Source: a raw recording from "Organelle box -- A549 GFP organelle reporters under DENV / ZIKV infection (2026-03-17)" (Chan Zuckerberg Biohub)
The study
Live human lung adenocarcinoma A549 cells, each well carrying one GFP-tagged organelle marker, were imaged in 3D every 6 h on a spinning-disk confocal, in two uninfected wells, one Dengue-infected well and one Zika-infected well for this marker.

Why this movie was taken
It is one uninfected control field (well A1) of 18 for this marker, to set beside the infected fields. Nobody picked it for what it shows, and fields of one well may overlap. Left panel: GFP-tagged NPM1, a nucleolus marker, as the archive's maximum projection, which may not span the whole cell depth; it is reduced in size, shown at gamma 0.7 with fixed contrast, and the brightest parts can saturate. Right panel: label-free phase of the same field, one plane, reconstructed from brightfield. There are 5 frames, at 0, 6, 12, 18 and 24 h after the first; filming began a few hours after virus was added to the infected wells. Scale 0.353 µm per pixel. Cells can move, divide or detach unseen between frames, and bleaching, drift and focus are uncorrected.

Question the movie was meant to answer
Without virus, what do the NPM1 signal, the nuclei and the cells look like over 24 h, and does anything change?

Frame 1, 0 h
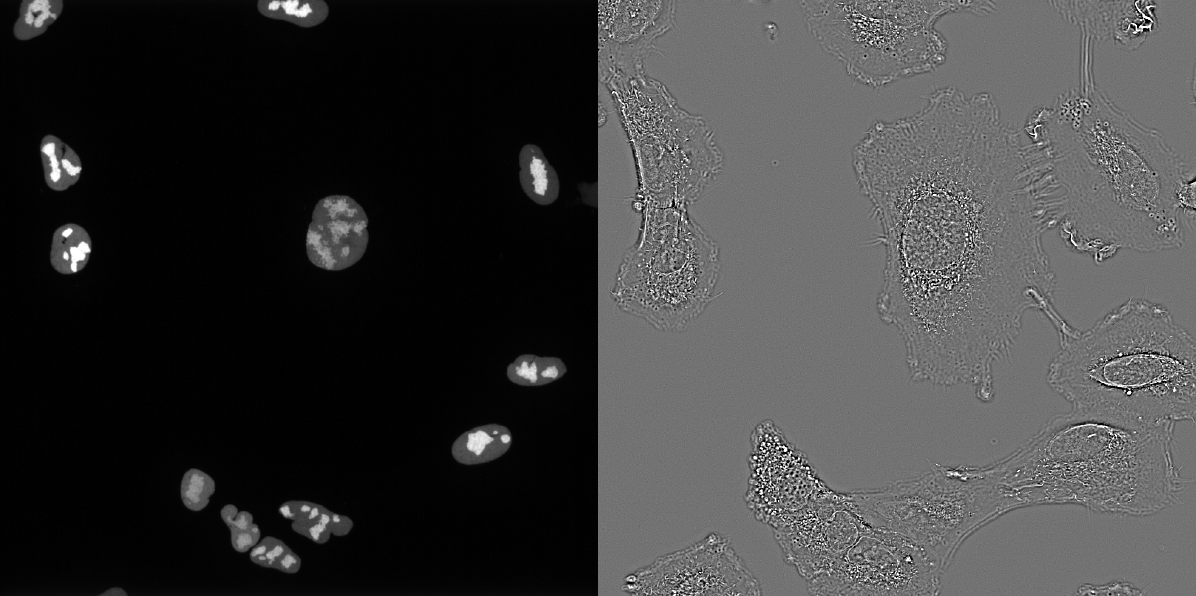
Ribosome production is the process on view here. NPM1 is an abundant protein of the granular component, the outer nucleolar layer where pre-ribosomal subunits mature. From other work, it forms pentamers that bind rRNA and arginine-rich proteins, helping the nucleolus hold together as a liquid-like condensate (PMC4786410) while exchanging with a nucleoplasmic pool. Nucleolar stress can shift NPM1 into the nucleoplasm (PMC5133708), and flavivirus capsid proteins can enter nucleoli (PMC5709411), so this uninfected field sets the baseline of ordinary growth, division and cell-to-cell variation.

At the start, nearly all the nuclei look like interphase: NPM1 fills irregular, lobed nucleoli, typically about four times as bright as the nucleoplasm, with little in the cytoplasm, which fits active ribosome assembly but does not measure it. The central cell is very large, and its nucleus, about 450 µm² against roughly 200 µm² for most others, holds several ragged, dimmer nucleoli; it is probably polyploid, possibly also nearing mitosis. NPM1 partitioning differs between cells: two nuclei in the lower cluster have nucleoli only about twice as bright as a nucleoplasm that is itself a little brighter than usual, so low expression alone does not explain their faint nucleoli. Saturation hides detail in the brightest nucleoli. In the same cluster, some nuclei are deeply lobed or budded, perhaps from earlier faulty divisions. Most cells are flat and spread, some joined by thin processes, with open space to move into. None is clearly in mitosis; a faint signal beside a compact body at the field edge is cut off and unclear.

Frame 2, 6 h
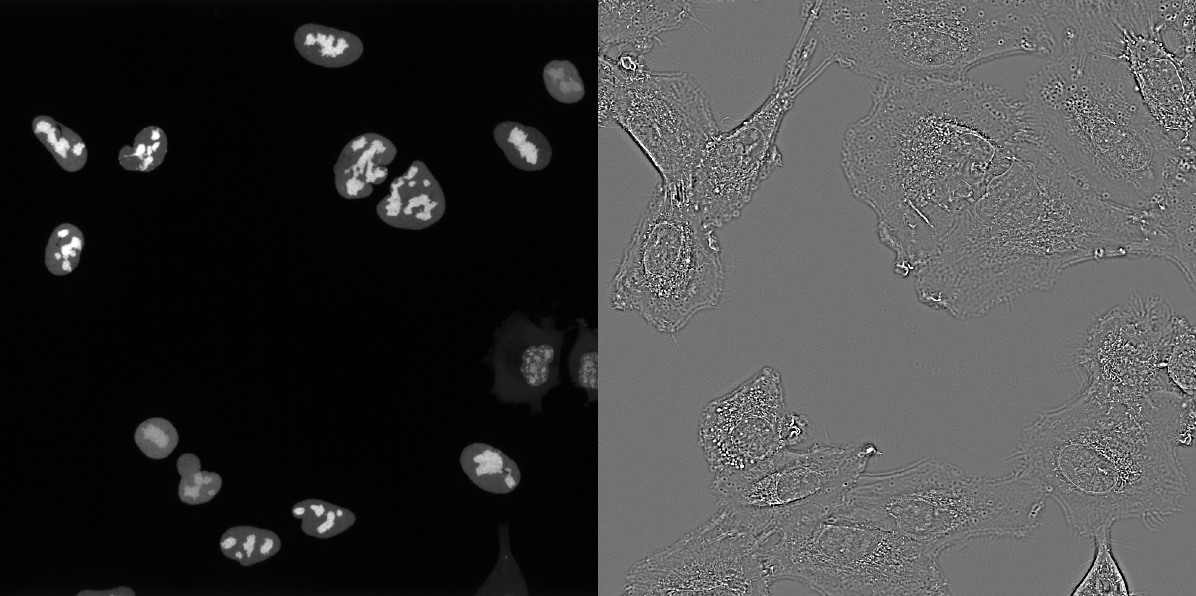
Cell division is now taking nucleoli apart and rebuilding them. Two neighbours near the right edge, almost certainly new sisters, have small nuclei crowded with NPM1 foci and residual NPM1 throughout the cytoplasm. They probably came from the cell with the elongated nucleus seen nearby at 0 h, although mitosis itself fell between frames. A third cell entering at the lower edge, thick and tapered in phase, also has NPM1 throughout its visible cytoplasm; its nucleus is out of view, but it has probably divided recently or is still dividing. In other cells, CDK1 activity shuts down RNA polymerase I (PMC4449194) and NPM1 disperses; after mitosis, NPM1 returns through nuclear import and gathers in prenucleolar bodies, whose contents move to nucleoli as rRNA transcription resumes (PMC9576876). The matched pair favours this explanation over nucleolar stress and suggests very recent mitotic exit.

The giant nucleus has been replaced by two large, facing nuclei of about 350 and 380 µm², each smaller than the original, with well-formed, brighter nucleoli. Phase suggests two overlapping cells, so its cell probably divided earlier in the interval, though failed cytokinesis is possible. Elsewhere, interphase nuclei keep compact nucleoli while cells migrate and spread; a budded nucleus persists in the lower cluster.

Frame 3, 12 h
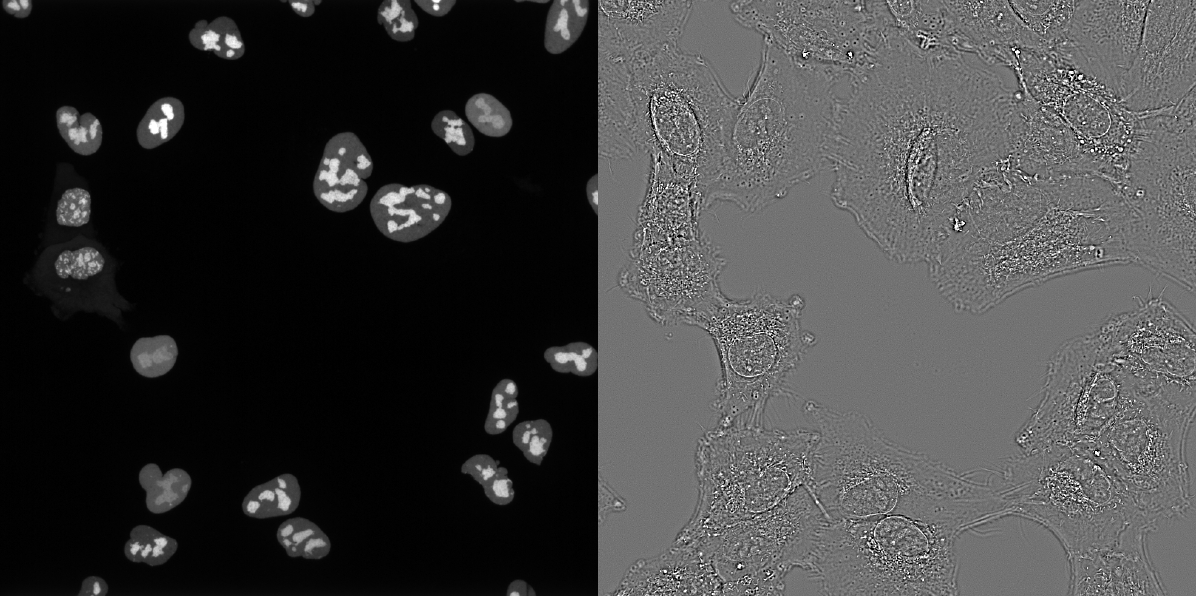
Another division has taken a nucleolar set apart and is now rebuilding it. At the left, two adjacent cells have small nuclei peppered with NPM1 foci and faint NPM1 in the cytoplasm, the same early post-mitotic state seen at the right at 6 h. Their mother was probably the lone cell with compact, bright nucleoli there. One daughter's nucleus is indented, and its few cytoplasmic specks may be leftover nucleolar material or tiny micronuclei.

At the right, no nucleus keeps that many-foci pattern; the nuclei there hold fewer, larger nucleoli without cytoplasmic NPM1. If the earlier sisters are among them, nucleolar reassembly and import finished within six hours. The two giant nuclei have moved slightly apart, and phase shows separate cell outlines, favouring completed cytokinesis.

One dim-nucleolus cell has migrated up from the lower cluster. Its nucleoli are only about 1.6 times as bright as the nucleoplasm, against about four times in most nuclei; the persistently budded nucleus and one at the upper right are similar. Their nucleoplasm is as bright as their neighbours' or brighter, so NPM1 is partitioned less strongly into their nucleoli. Low expression alone would not do this; approach to mitosis, mild stress or weaker rRNA synthesis could. Division and immigration are filling the field.

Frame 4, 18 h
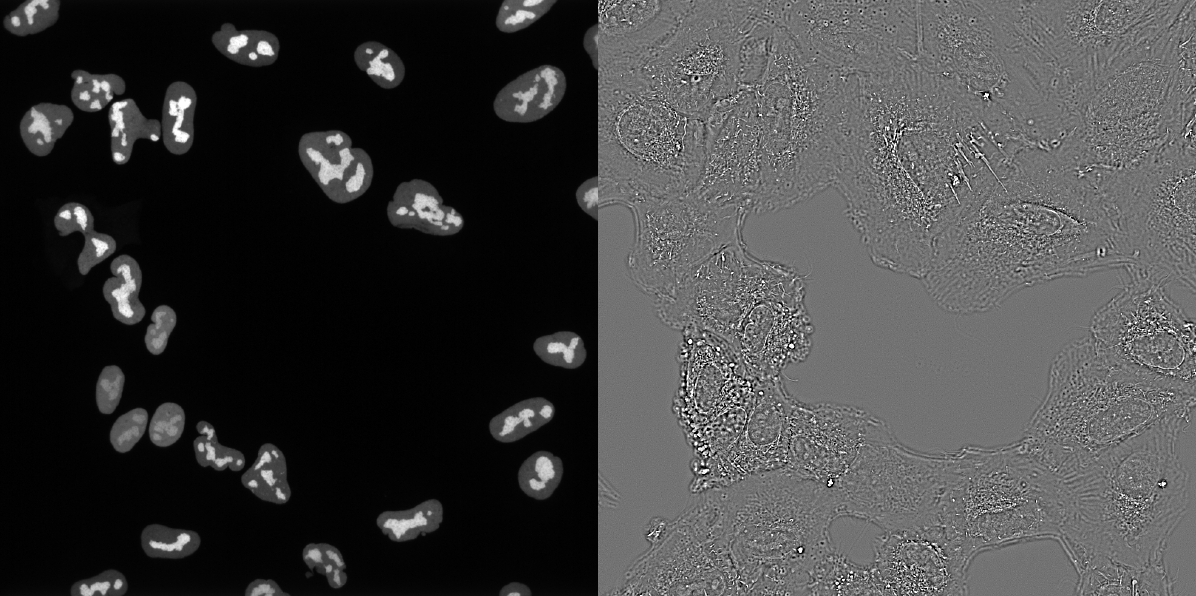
Division and nucleolar rebuilding are now visible across several families of cells. The left-hand pair, speckled with NPM1 foci at 12 h, has most likely become the neighbouring lobed nuclei with one or a few compact nucleoli. Only a trace of cytoplasmic NPM1 remains, around a nucleus drawn into two lobes joined by a narrow neck, probably the daughter indented at 12 h; fusion of foci and nuclear import largely finished within six hours. In the two giant nuclei, nucleoli have also merged into fewer, larger bodies.

Two dim-nucleolus nuclei of about 200 µm² have become four of about 130 to 155 µm², so both cells probably divided. All four again have nucleoli only about 1.6 times as bright as a relatively bright nucleoplasm. Weak nucleolar enrichment has thus apparently been passed through mitosis; approaching mitosis may have added to it at 12 h but cannot be the whole cause, and mild stress or a stable difference in nucleolar activity remains possible.

The brightest nucleus now has a nearly equally bright neighbour. It may be a sister, but both are larger than the single nucleus was at 12 h, so an arriving neighbour is as likely. One of the two extends an arm, tipped by nucleolar material, toward the other, perhaps left by a chromatin bridge if they are sisters. Several other nuclei are lobed or necked, so abnormal nuclear shape arises here without virus. Cells are also spreading into the shrinking gap.

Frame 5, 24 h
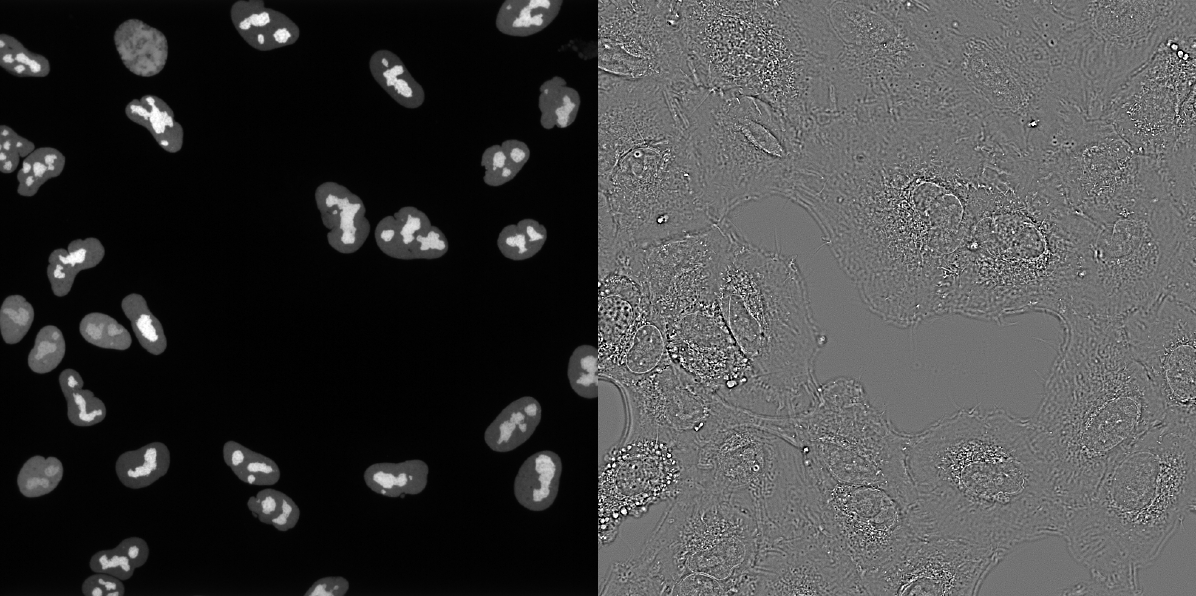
Nucleolar disassembly itself is now probably caught in the act. One large nucleus at the upper left, about 280 µm², has lost its compact nucleoli, and NPM1 fills it in a mottled pattern, brighter than most neighbours' nucleoplasm. Late prophase fits best: NPM1 leaves the dissolving nucleoli while condensing chromosomes exclude it, leaving the darker patches. Its cell is still flat in phase, so nucleolar stress remains possible. It lies near where the two bright nuclei were at 18 h and may be one of them; if so, that pair were probably not newborn sisters.

At the right, two matched nuclei with compact nucleoli, each about half the area of a large nucleus seen there at 18 h, have probably replaced it, indicating another division. Four dim-nucleolus nuclei persist, slightly fuller, with recognisable nucleoli still less than twice as bright as the nucleoplasm. Their weak nucleolar enrichment has neither deepened nor recovered, which argues against progressive stress but does not exclude a steady, mild one. Droplet-rich cytoplasm surrounds some of them; its cause is unclear.

The bright nucleus's arm is no longer visible; it may have retracted, though these cells moved too far to track securely. The giant pair has come back together, and spreading cells have narrowed the gap. Thus uninfected nucleoli keep cycling through mitosis, and lobed nuclei persist, with no field-wide NPM1 loss or relocation over 24 h.

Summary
NPM1 lives in the granular component, where pre-ribosomal subunits mature, and its assembly follows the cell cycle. In most interphase nuclei it fills a few compact nucleoli about four times as bright as the nucleoplasm. From other work, CDK1 represses RNA polymerase I in mitosis (PMC4449194) and nucleoli disassemble; nuclear import plus renewed rRNA transcription gathers NPM1 again.

At 0 h nearly all nuclei were interphase. By 6 h, probable sisters at the right had many NPM1 foci and cytoplasmic NPM1, another cell at the lower edge had cytoplasmic NPM1, and one giant nucleus had been replaced by two. At 12 h a left-hand pair showed the same early post-mitotic state; by 18 h its likely successors had one or a few nucleoli and only a trace of cytoplasmic NPM1. Two nuclei with weakly enriched nucleoli had become four. At 24 h one nucleus with dispersed, mottled NPM1 was probably in prophase. Division, immigration and spreading raised the nuclei in view from about 13 to about 30. No mitosis was seen directly from start to finish.

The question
The movie answers this partly. Without virus, NPM1 stays concentrated in compact nucleoli in most nuclei at every time point, with no sustained fall in typical nucleolar or nucleoplasmic signal and no field-wide dispersal or cytoplasmic shift. The cells stay spread, migrate and divide, narrowing the open space.

What changes is local: post-mitotic foci with cytoplasmic NPM1 (6 and 12 h), recovery (18 h), and one mottled nucleus (24 h). Lobed or budded nuclei occur throughout. A minority of nuclei hold NPM1 only weakly in nucleoli, with a relatively bright nucleoplasm; other uninfected fields also contain such nuclei, though one from the second well has none. Neither nuclear shape nor weak nucleolar contrast alone would therefore indicate infection. Six-hour gaps make lineages and mitotic timing inferred; saturation and projection prevent judging small changes in amount. One field cannot give frequencies or a comparison with infection.

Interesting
1. A giant, probably polyploid cell seems to have divided: one nucleus of about 450 µm² at 0 h, two of about 350 and 380 µm² at 6 h, separate outlines at 12 h. Its ragged, dim nucleoli at 0 h may have been approaching mitosis. Division is likely; polyploidy is unproven. Test with DNA content, chromosome counts and imaging every few minutes.

2. Nuclear shape may be reset or damaged by division. A budded nucleus (0, 6, 12 h) probably gave rise to smoother nuclei at 18 h, whereas a bright nucleus then carried an arm tipped with nucleolar material, perhaps from a chromatin bridge containing rDNA. Confidence is low because tracking is uncertain and the bright nucleus may not be newborn. Test with DNA and lamina labels, rDNA FISH and fast imaging.

3. Weak nucleolar enrichment of NPM1 looks heritable. The nucleoli of this lineage are only about 1.6 to 2 times as bright as the nucleoplasm, which is usually brighter than in neighbours, so redistribution fits better than low expression. It seems to persist through two divisions and often accompanies granular or droplet-rich cytoplasm. Lower rRNA synthesis or mild chronic stress, which can move NPM1 into the nucleoplasm (PMC5133708), could cause it; so could cell thickness or a clonal trait. The association is moderately clear, its cause unknown. Test with lipid-droplet and lysosome dyes, total NPM1 staining and nascent-rRNA labelling across many clones.

